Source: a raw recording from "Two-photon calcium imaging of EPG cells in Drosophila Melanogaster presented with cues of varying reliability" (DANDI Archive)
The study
The authors image EPG head-direction (compass) neurons in head-fixed Drosophila walking on an air-supported ball, and ask how cue reliability shapes the head-direction signal and how cues are combined and learned.

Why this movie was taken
It is one of many recordings, not chosen for what it shows. Adult female, fly 66, 60D05/GCaMP7f; GCaMP7f brightens with calcium, a proxy for activity. A bright stripe rotates around the fly in open loop, regardless of its turns; stripe speed, direction and position are not given. The protocerebral bridge, a row of glomeruli, runs across the frame; each half maps the full circle of directions. Top: fluorescence. Bottom: rise above each pixel's 20th percentile in this clip, more smoothed; leftover brain movement also shows there. Two-photon volumes (9.18/s), mean of 12 planes, two volumes averaged per frame: 138 frames, about 0.22 s apart, 0 to 29.88 s. Averaging planes hides depth. Rotated 90 degrees, possibly mirrored; rigid in-plane motion correction; no bleaching correction; fixed contrast; scale not recorded. Ball heading (cumulative degrees): 0 at 0 s, -36 at 5 s, -160 at 9 s, -162 at 14 s, -168 at 20 s, -277 at 27 s, with reversals between.

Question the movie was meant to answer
How, if at all, does the distribution of EPG activity along the bridge change over time while the stripe rotates independently of the fly?

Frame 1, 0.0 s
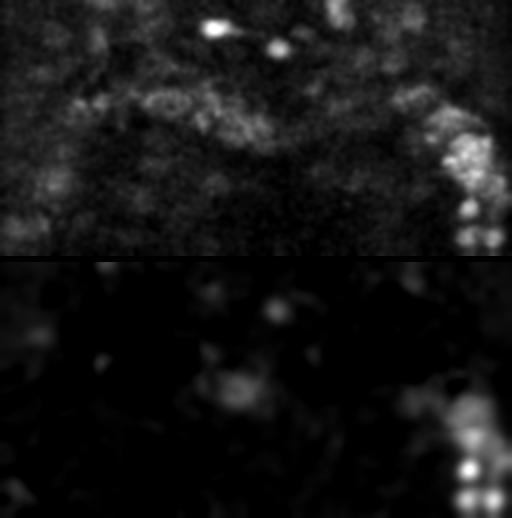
The EPG neurons form the fly's compass. From other work, their dendrites tile the ellipsoid body ring and their axons end in glomeruli of the protocerebral bridge, so one bump of activity on the ring appears twice here, once in each half. Local excitation and broad inhibition keep the bump compact, PEN neurons shift it as the fly turns (PMC5440168), and inhibitory ring neurons tie it to visual landmarks through plastic synapses. Rotating the stripe regardless of the fly's turns sets these cues in conflict: the bump could follow the stripe, follow self-motion, mix the two or drift.

At this moment EPG calcium is concentrated in the outer glomeruli of one half of the bridge, with a weaker rise in the other half near the midline. Because the map repeats in the same order along both halves, an outer and an inner peak are what a single heading bump should give. Unequal strength may reflect depth or expression as well as activity. The compact round spots beside the outer glomeruli are probably cell bodies. The same three appear in the opening frame of another recording of this fly, so they probably mark a slightly different imaging depth at the start of a scan, and their brightness need not report activity. The remaining glomeruli are dim, but one frame cannot show which cue holds the bump there.

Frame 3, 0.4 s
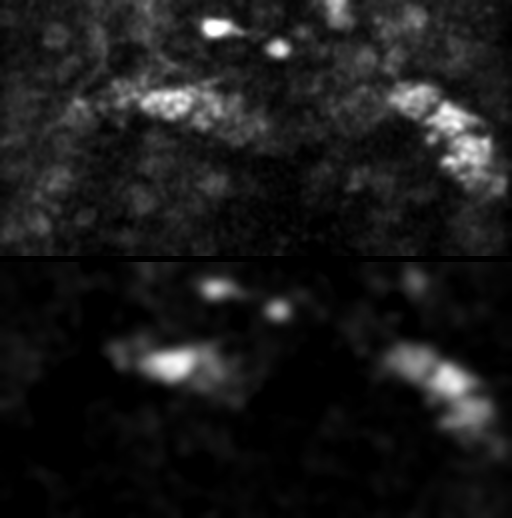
The EPG bump is moving round the compass and strengthening. Calcium rises successively in glomeruli closer to the midline in one half, while in the other half the peak leaves the near-midline glomeruli for more lateral ones. Both peaks thus step the same way along the bridge, as expected when one bump rotates through the repeated map. This supports reading them as two copies of one heading signal. The half that looked weak already matches its partner at 0.2 s relative to baseline. The round spots beside the outer glomeruli are gone by then, too abruptly for calcium decay, so the imaging depth was probably still settling at 0.0 s and explains part of the earlier inequality.

The shift spans one to two glomeruli, about 75 degrees, in 0.4 s, which is fast. Persisting signal in the outer glomeruli may be GCaMP decay trailing behind the bump. The ball turns only 9 degrees net in this second, so a turn acting through PEN neurons would have to be undone within it; ring-neuron input from the moving stripe could also drive the shift.

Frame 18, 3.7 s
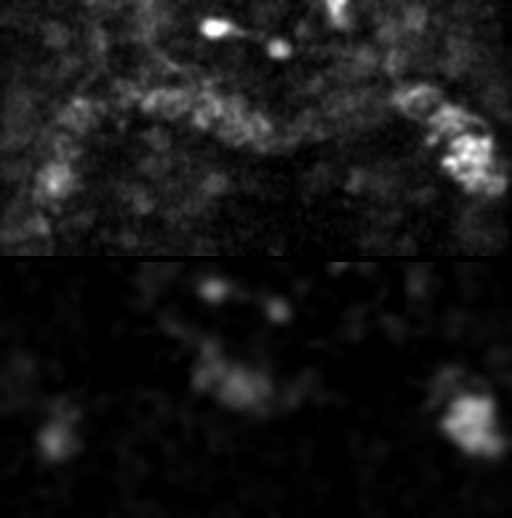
The EPG bump swings back and forth rather than circling steadily. In both halves, activity peaks a little beyond its 0.4 s position at about 0.8 s, steps back by about two glomeruli by 1.7 s, returns by 2.6 s, then retreats again to sit now in the outer glomeruli of one half and near the midline in the other. The 0.4 s shift was therefore one leg of an oscillation of about 90 to 100 degrees, not the start of a sustained rotation.

The half with near-midline activity also gains a separate rise at its outer end, largest at 3.5 s. A circular map predicts this: a bump near the seam where the circle is cut open appears at both ends of the row. It need not mean a second heading.

The ball turns only 29 degrees net in the first 4 s and changes by at most 15 degrees from one second to the next. Self-motion input through PEN neurons would fit these larger swings only if the fly turned back and forth between readings. A passing stripe that tugs the bump through ring neurons without capturing it is at least as likely. The bump is weaker at this extreme, perhaps from less drive, though a raised baseline in often-active glomeruli could also shrink it.

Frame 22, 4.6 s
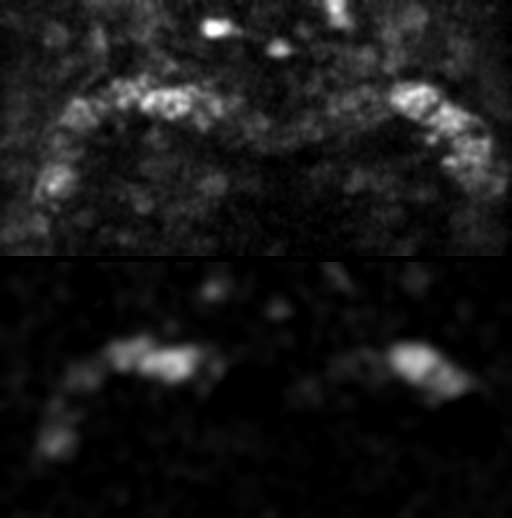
The EPG bump is relocating quickly, and probably crosses the seam of the circular map instead of simply swinging back. It holds still until 3.9 s, then weakens. By 4.4 s calcium is spread thinly: the outer-end glomerulus of one half is strongest, and glomeruli near the midline of the other half have risen with it, as one heading just past the seam predicts. By 4.6 s two compact peaks re-form midway along the halves, while the outer-end signal fades.

This sweep spans just over half the circle in about half a second. The glomeruli behind the seam dim at 4.4 s while those on the far side rise in both halves, so the short way back, between three and four glomeruli, is not the path the activity takes. A jump to a competing site remains possible, with the seam activity a brief remnant. Calcium kinetics and frame averaging blur the two. In either case, the low, dispersed signal suggests inhibition briefly failed to select one site, then regained control. This weakens the pure-oscillation reading. The ball turns only 7 degrees net from 4 to 5 s, so stripe-driven ring-neuron input is likelier than a turn of this size.

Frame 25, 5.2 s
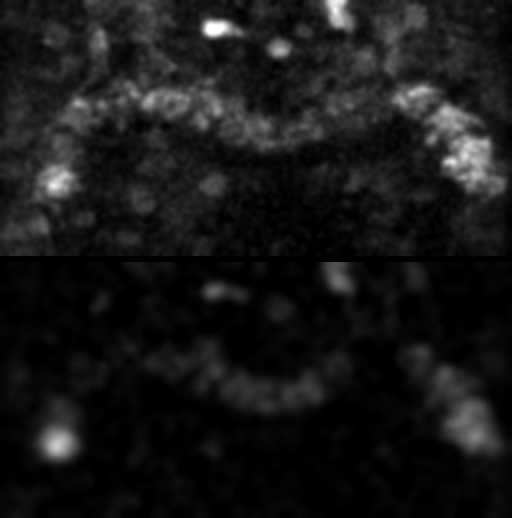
The EPG bump leaves the middle of the map and returns to the seam where the circle is cut open. It is strongest and most compact at 4.8 s, midway along both halves. By 5.0 s those peaks weaken as calcium spreads outward through neighbouring glomeruli in one half and toward the midline in the other, the same step along the repeated map. By 5.2 s both outer ends lead, with a weaker rise around the midline, as one seam-straddling bump predicts.

This is close to the heading held at about 3.9 s. The bump has moved on in the same direction in which it came over the seam at 4.4 s, so the path most consistent with the intermediate frames is one whole lap in about 1.3 s. An excursion there and back remains possible, because the signal was so dispersed at 4.4 s. A lap would not reflect a turn of equal size: the ball changes only 7 degrees from 4 to 5 s, and a full turn would appear in its cumulative heading. Stripe-driven ring-neuron input is the likelier cause. Old and new sites overlap at 5.0 s, which could be real sliding, competition between two sites, or lingering GCaMP signal.

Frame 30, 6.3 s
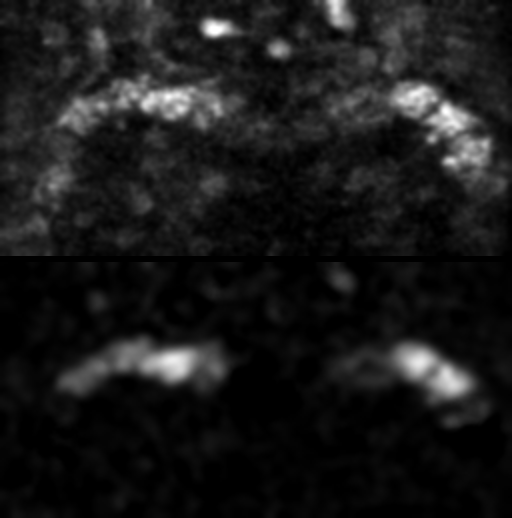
The EPG bump reverses and swings from the seam back to the middle of the map, near its 4.8 s heading. Activity straddles the seam until 5.5 s, then flattens at 5.7 s, with weak calcium spread across most of the bridge. At 5.9 s intermediate glomeruli lead, toward the midline in one half and farther out in the other. By 6.1 s compact peaks stand midway along both halves, and by 6.3 s they have strengthened while the outer ends and midline have dimmed.

The intermediate stage favours sliding over a jump, although the broad signal at 5.7 s suggests that inhibition again held the bump loosely. Repeated weakness around the seam and recovery mid-map, visible in raw fluorescence too, could mean that one heading receives stronger ring-neuron support, or that drive rises with turning.

This leg is a true reversal, unlike the probable lap just before it. The bump covers about 180 degrees in 0.9 s, while the ball moves only 21 degrees net from 5 to 6 s. A turn acting through PEN neurons could contribute but would not by itself give a swing of this size; the moving stripe remains a likely driver.

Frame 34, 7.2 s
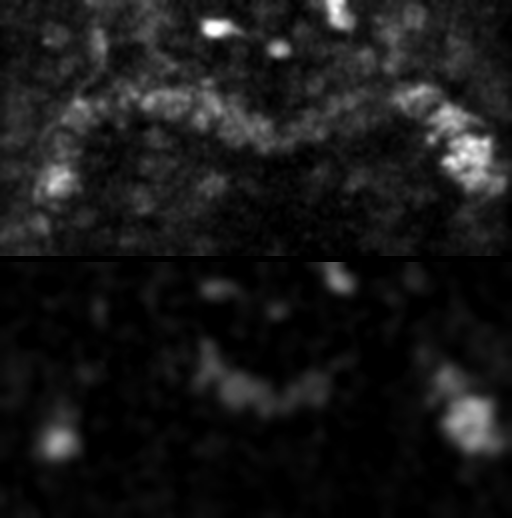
The EPG bump reverses again and slides from mid-map back to the seam. The reversal itself is visible here. From 6.3 to 6.5 s activity still edges away from the seam: in one half the peak leans toward the midline as the outer glomerulus dims. At 6.8 s that outer glomerulus rises again, and by 7.2 s it leads. In the other half the peak moves toward the midline, while the seam's second copy appears at the outer end. Old and new sites overlap at 6.8 to 7.0 s, so this looks like a slide of about three glomeruli, slightly blurred by calcium decay.

This turning point is a clear swing rather than a lap. Mid-map stays recur at about 0.8, 2.6, 4.8 and 6.5 s, some 1.9 s apart on average. The ball turns 47 degrees between 6 and 7 s, so PEN input could add to this leg. The earlier legs had little net turning, so a rhythm set by the moving stripe through ring neurons fits the series better. The bump is again weaker at this side of the seam, which supports a heading-dependent or turn-dependent drive. Opposite changes in neighbouring glomeruli argue against brain movement as the cause.

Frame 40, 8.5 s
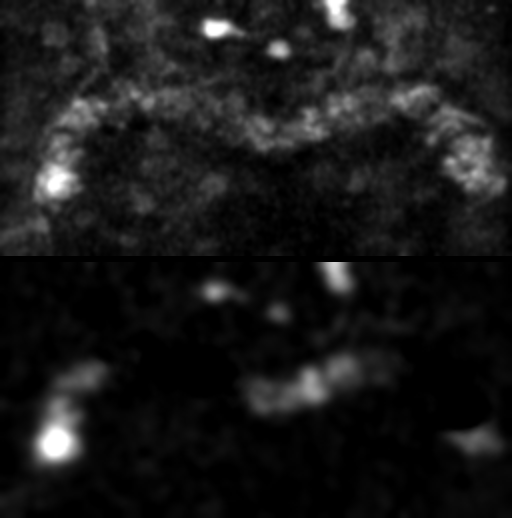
The EPG bump carries on in the direction of its last slide and crosses the seam instead of turning back to mid-map. From 7.2 to 8.1 s it hovers there: one outer end stays strong, while the opposite outer end rises at 7.4 s and then fades, a small retreat. Between 8.1 and 8.5 s the balance flips. The previously strong end dims, the opposite end becomes the brightest site, and the near-midline peak passes into the other half. The middle of each half stays dim, so the heading takes the short way round, as expected when the two ends of each half's map adjoin on the ring.

Pausing and then crossing fast could reflect a turn driving PEN input after ring-neuron input had held the bump. The ball does turn 73 degrees between 8 and 9 s, about as far as the bump moves, so self-motion is a good candidate for this step, although stripe motion could also do it.

Raw fluorescence is also high at the new site, so the bump is not inherently weak around the seam, which favours drive that varies with movement or time.

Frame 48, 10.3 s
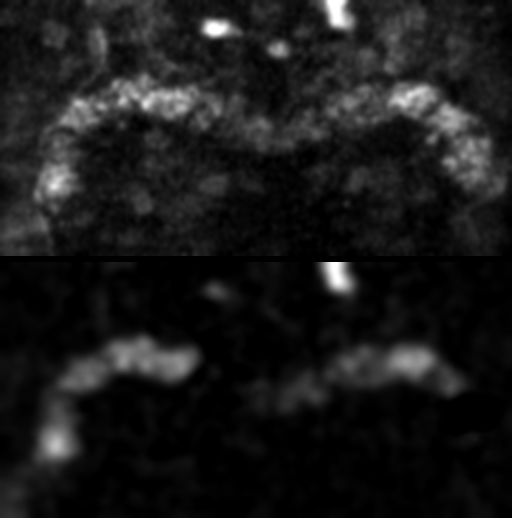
The EPG bump pauses beside the seam, then spreads onward the same way, toward the middle of the map. Until 9.2 s the strong outer end holds, though dimming. At 9.4 to 9.6 s the opposite outer end rises and near-midline activity spreads back across the midline, a small retreat of about 30 degrees. By 10.0 s this second end is fading and the signal is low. By 10.3 s calcium has advanced toward the midline in one half and outward in the other. Its leading edge is two to three glomeruli on, but the outer end stays active, so the centre of the bump has moved only about one glomerulus and the bump has widened. The outer-end residue may be GCaMP decay or part of this broad bump.

Having left mid-map at about 6.5 s and crossed the seam, the bump has now gone most of the way round.

The ball turns back 39 degrees between 9 and 10 s and forward 38 between 10 and 11 s, which matches the small retreat and the advance in order. PEN input could therefore contribute to both, while the stripe could also time them.

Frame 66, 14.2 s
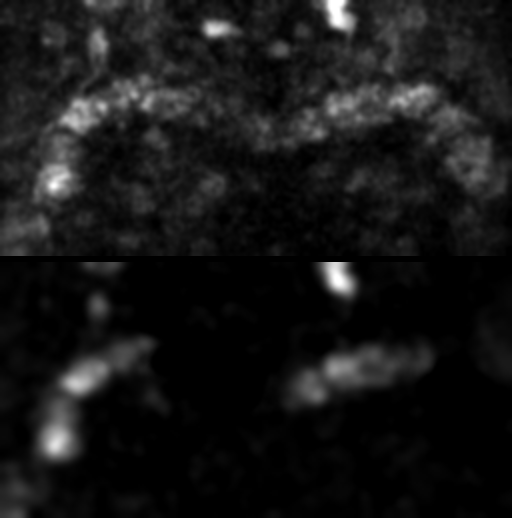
The EPG bump abandons its advance toward mid-map and settles on the mid-map side of the seam, but it keeps rocking there rather than holding still. From 10.5 to 11.6 s calcium fades from the middle of both halves; the strong outer end is left, activity straddles the midline, and the opposite outer end lights up, as one seam-straddling bump predicts. By 12.4 s the bump has advanced again by nearly two glomeruli and that second end is silent. It eases back by 13.5 s and leans forward once more toward 14.2 s. The first retreat spans about 90 degrees and the later rocking only 30.

The forward extremes come near 10.5 and 12.4 s and the backward ones near 11.6 and 13.5 s, a rhythm of about 1.9 s. The ball stays within 4 degrees from 11 to 14 s, so alternating turns acting through PEN neurons cannot easily set it. In another fly of this study, which scarcely turned under a rotating stripe, the compass activity cycles with the same 1.9 s period. A stripe passing repeatedly and tugging the bump through ring neurons is therefore the better explanation, with recurrent excitation keeping the bump near one heading between tugs. The stripe's path is not given, so this remains an inference.

The outer-end signal persists for four seconds, so at 10.3 s it reflected continuing activity in a broad bump, not GCaMP decay.

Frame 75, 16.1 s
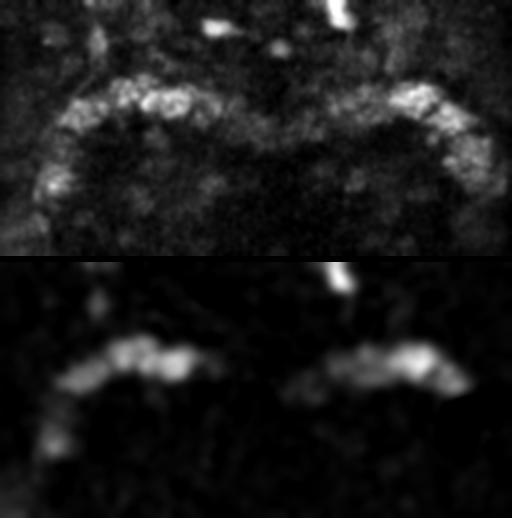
The EPG bump ends its hold with another small retreat to the seam, then moves rapidly into mid-map. At 14.4 s activity leans slightly toward mid-map, but by 15.3 s the peaks are weak, calcium spans the midline and the opposite outer end has risen, as one seam-straddling bump predicts. That end fades by 15.7 s while the first outer end becomes strongest. By 16.1 s strong peaks stand midway along both halves, toward the midline in one and outward in the other.

This is about two to three glomeruli in 0.4 s, roughly 100 degrees. Activity joins the old and new sites, which suits a fast slide, although GCaMP decay could leave the outer-end signal after a jump.

The forward lean at 14.4 s, the retreat at 15.4 s and this advance continue the roughly 2 s rocking of the hold, so the same periodic drive, probably from the stripe, may have timed the move. The ball turns 33 degrees between 15 and 16 s, so PEN input could have added to it and helped carry the bump farther than before. Retreat before advance also occurred around 9.4 s.

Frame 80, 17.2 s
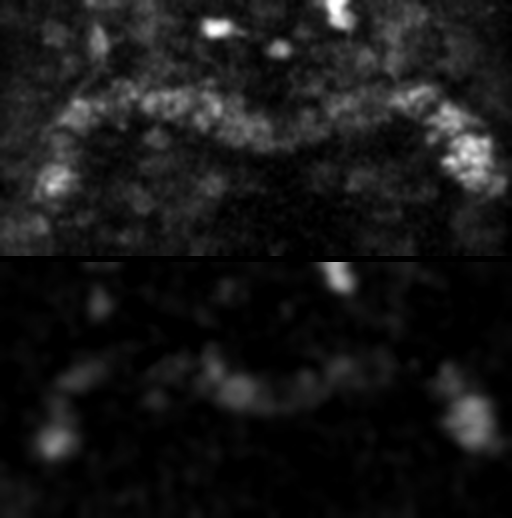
The EPG bump pauses mid-map, loosens, and ends near the seam, by a route that the signal does not settle. Both peaks hold until 16.4 s. At 16.6 s they weaken while calcium rises around the midline and at the outer end the bump had left around 15.7 s. At 16.8 s activity is almost even along both halves, as if inhibition briefly selected no heading. By 17.0 s the opposite outer end leads, and by 17.2 s mid-map is dim and the first end is still active, as a bump near the seam predicts.

The first outer end rises before the opposite one, which is the order expected if the bump retreats across the seam. Some mid-map signal lingers at 17.0 s, so a forward slide through adjoining glomeruli, completing a lap, is not excluded, and neither is a handover between two sites. GCaMP decay would blur all three.

The ball changes only 14 degrees between 16 and 17 s, so a turn acting through PEN neurons cannot easily account for so large a move; stripe-driven ring-neuron input is more plausible. The leading end is brightest in raw fluorescence, so its modest rise partly reflects a high baseline.

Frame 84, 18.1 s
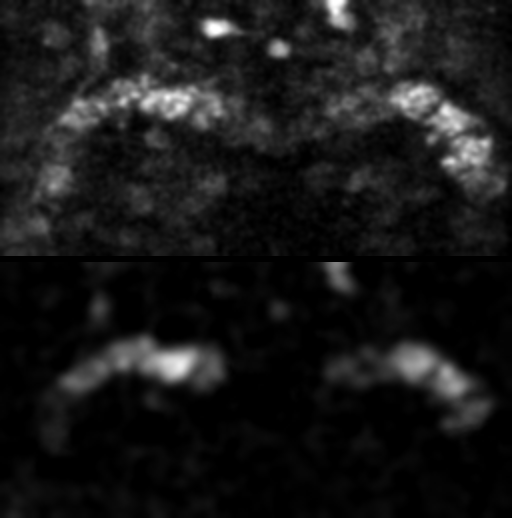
The EPG bump waits at the seam, loosens, then re-forms strongly in mid-map, probably by reversing. Until 17.7 s one outer end stays strongest, while the opposite outer end stays weakly active and spreads slightly inward. By 17.9 s calcium is spread thinly over much of both halves, as if inhibition again held the bump loosely. By 18.1 s peaks stand midway along both halves, the midline is dim, and weaker activity trails to the outer glomeruli.

In the half whose outer end led, activity steps inward through adjoining glomeruli, which favours a slide back. The other half lights up so broadly that continuing forward across the seam is not excluded; a broad bump or GCaMP decay could blur the two.

The swing spans about 150 degrees in 0.4 s, but the ball changes only 13 degrees from 17 to 18 s, so it fits a periodic tug by the stripe better than a turn acting through PEN neurons. In other work bump strength rises with turning speed (PMC5440168), but the fly shows little net turning here, so the abrupt strengthening may reflect ring-neuron drive that differs between headings.

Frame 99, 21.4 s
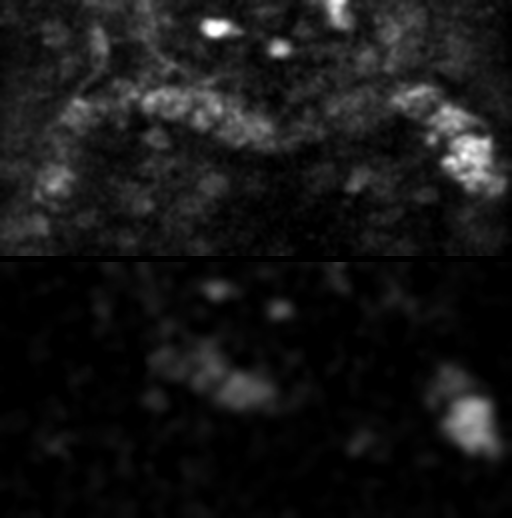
The EPG bump alternates between mid-map and the seam side, holding mid-map and then slipping toward the seam, twice. Mid-map peaks last to 18.8 s. At 19.0 s both outer ends and the midline rise as the bump passes close to the seam. By 19.2 s calcium has moved outward in one half, to its end, and weakly toward the midline in the other, about two to three glomeruli in all. At 19.6 s that outer end still leads while the other half has already recovered its mid-map peak, so old and new sites overlap. By 19.9 s both mid-map peaks are strong and compact, and they last to 20.3 s. The opposite outer end flares again at 20.7 s as the peaks loosen; mid-map partly recovers at 20.9 s, and by 21.4 s the seam-side heading is back.

Activity fills the glomeruli in between at 19.6 s, favouring swings over laps and supporting a reversal at 18.1 s. Seam-side visits at 17.2, 19.2 and 21.4 s keep the roughly 2 s rhythm. The ball changes by 15 degrees or less in each second from 18 to 20 s, so turns acting through PEN neurons explain these 100-degree swings poorly, and a rhythm set by the stripe remains the better guess. A 47-degree turn between 20 and 21 s could have contributed to the second slip.

The outer end remains bright in raw fluorescence, so baseline subtraction partly explains its weaker rise.

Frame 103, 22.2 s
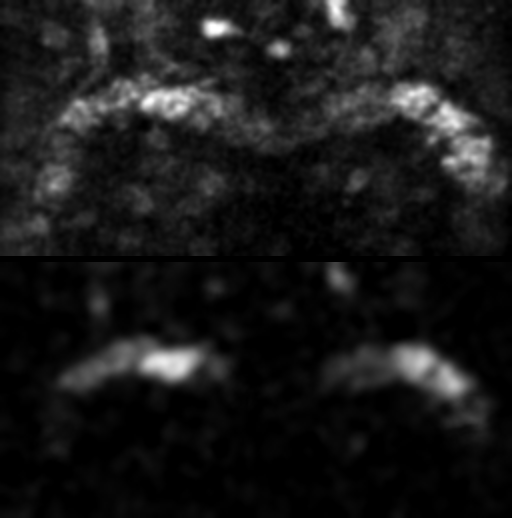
The EPG bump swings back from the seam-side heading to mid-map, completing another cycle of the alternation. At 21.6 s it loosens: calcium spreads weakly over much of both halves while the old outer end still leads. By 21.8 s peaks appear midway along both halves, two to three glomeruli away, toward the midline in one and outward in the other. They strengthen to 22.2 s as the old outer end and midline dim. Old and new sites overlap, so a fast slide and a handover between two competing sites, blurred by GCaMP decay, both remain possible.

A weaker shoulder extends beyond the new peak in the direction of travel in both halves. Those glomeruli were quiet at 21.4 s, so this is new activity rather than decay: a broad bump, or drive still pushing it onward.

The return, about 2 s after the 20.3 s stay, continues the rhythm. The bump moves about 120 degrees while the ball changes only 14 between 21 and 22 s, which again suits a stripe-set rhythm better than alternating turns acting through PEN neurons.

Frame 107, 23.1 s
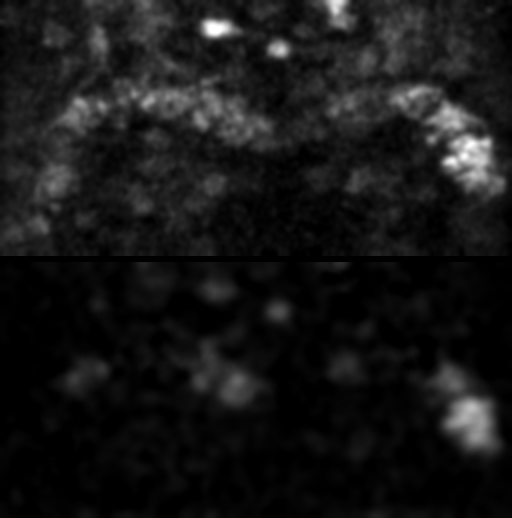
The EPG bump reverses again, leaving mid-map for the seam-side heading. By 22.5 s both peaks weaken as the outermost glomeruli of one half begin to rise. At 22.7 s calcium is low and spread over most of the bridge, and the opposite outer end rises for one frame along with the midline, as a bump briefly reaching the seam predicts. By 22.9 s the first outer end leads, and by 23.1 s it stands alone as the main peak, with a copy near the midline in the other half, about two glomeruli from the start. That copy is dimmer, but it has risen just as much relative to its own baseline, so the difference is probably in expression or depth rather than activity.

This seam-side return comes 1.7 s after the last, extending the roughly 2 s alternation. The ball changes only 2 degrees from 22 to 23 s, so a turn acting through PEN neurons is an unlikely cause and the moving stripe a likelier one. A faint matched pair persists where the shoulder was, though the stronger mid-map sites have dimmed. Simple GCaMP decay fits poorly; a weak competing heading is possible, but higher mid-map baselines could hide residual signal there.

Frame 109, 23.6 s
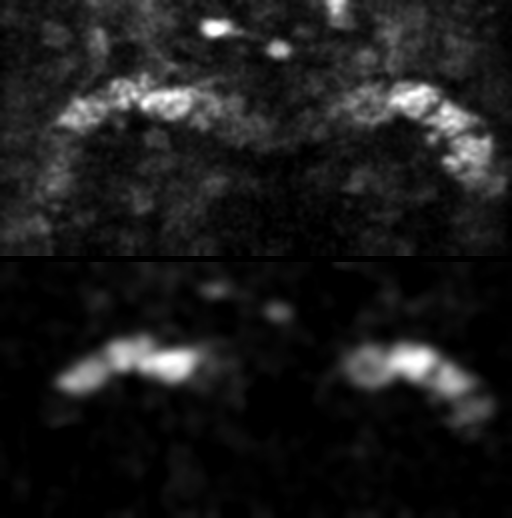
The EPG bump swings back to mid-map for another cycle, in a shorter time than before. At 23.3 s the outer end of one half still leads, but weak calcium already creeps outward from the near-midline glomeruli of the other half. By 23.6 s both halves carry strong peaks about two glomeruli away, and the near-midline copy is gone. Most of the move fits into one frame interval, roughly 100 degrees in 0.2 s.

The new peaks sit between the old site and the faint matched pair seen at 23.1 s. This favours a fast slide over a handover to that competing heading, although the broad bump now includes those glomeruli. One half spreads ahead of its peak and the other trails behind, so GCaMP decay alone cannot explain the width; the known half-glomerulus offset between the two maps may contribute.

This move does come with turning: the ball turns back 57 degrees between 23 and 24 s, one of the largest one-second changes in the recording. A quick turn acting through PEN neurons could add to the periodic drive, which would explain both the strengthening and a return only 1.4 s after the last mid-map stay.

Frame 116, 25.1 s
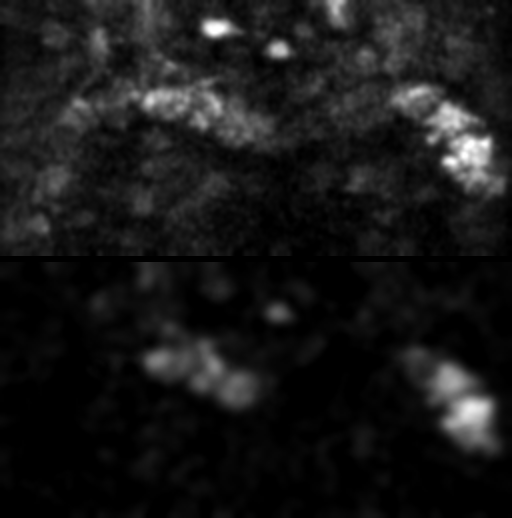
The EPG bump briefly edges past its 23.6 s heading, then slides back toward the seam in steps. At 23.8 to 24.0 s activity is strongest and leans further outward in one half and toward the midline in the other. By 24.4 s both halves have stepped back by about a glomerulus, where the bump pauses until 24.6 s. It then slips on. By 25.1 s the outer end of one half leads, while the other carries a weak, broad copy reaching toward the midline.

This slower return shows neighbouring glomeruli trading activity in order, including a stay at an intermediate heading. That favours a continuous attractor shifted gradually over a handover between two fixed sites. The ball turns 55 degrees between 24 and 25 s, opposite to its turn in the previous second, as the bump also reverses, so PEN input is a good candidate here, though stripe motion could contribute.

The bump is strongest as this turning takes place, even though its own position is then nearly still. In other work bump strength rises with turning speed (PMC5440168), which fits, given that calcium lags activity. Heading-dependent drive remains possible, and high baseline at the outer end exaggerates the weakening there.

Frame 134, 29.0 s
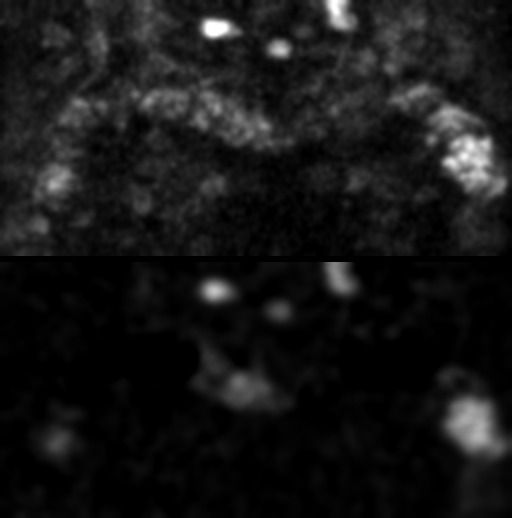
The EPG bump keeps swinging, but its swings now end closer to the seam, are smaller and come faster. At 25.7 s it rebounds about a glomerulus toward mid-map, compact and strong in both halves. By 26.4 s it has slipped back: the opposite outer end lights up and weak calcium reaches the midline, as one seam-straddling bump predicts. A rebound at 26.8 s silences that end. The bump reaches the seam again at 27.5 s, rebounds to a mid-map side peak at 27.9 s, and straddles the seam once more at 28.4 s. By 29.0 s one outer end dominates, with a weak near-midline copy and the opposite end fading, so the bump has pulled slightly back.

Seam visits now come about 1 s apart (26.4, 27.5, 28.4 s), half the earlier interval. Twice per earlier cycle is what a periodic tug could give if the bump sat where it was pulled from both sides, but this is a guess. The ball turns 55 degrees between 25 and 26 s and 3 between 26 and 27 s, so turning acting through PEN neurons may have helped move the bump toward the seam, but explains the quick swings poorly.

Bright spots off the bridge brighten and dim with particular headings, so they are probably cell bodies or neurites of tuned neurons rather than signs of brain movement.

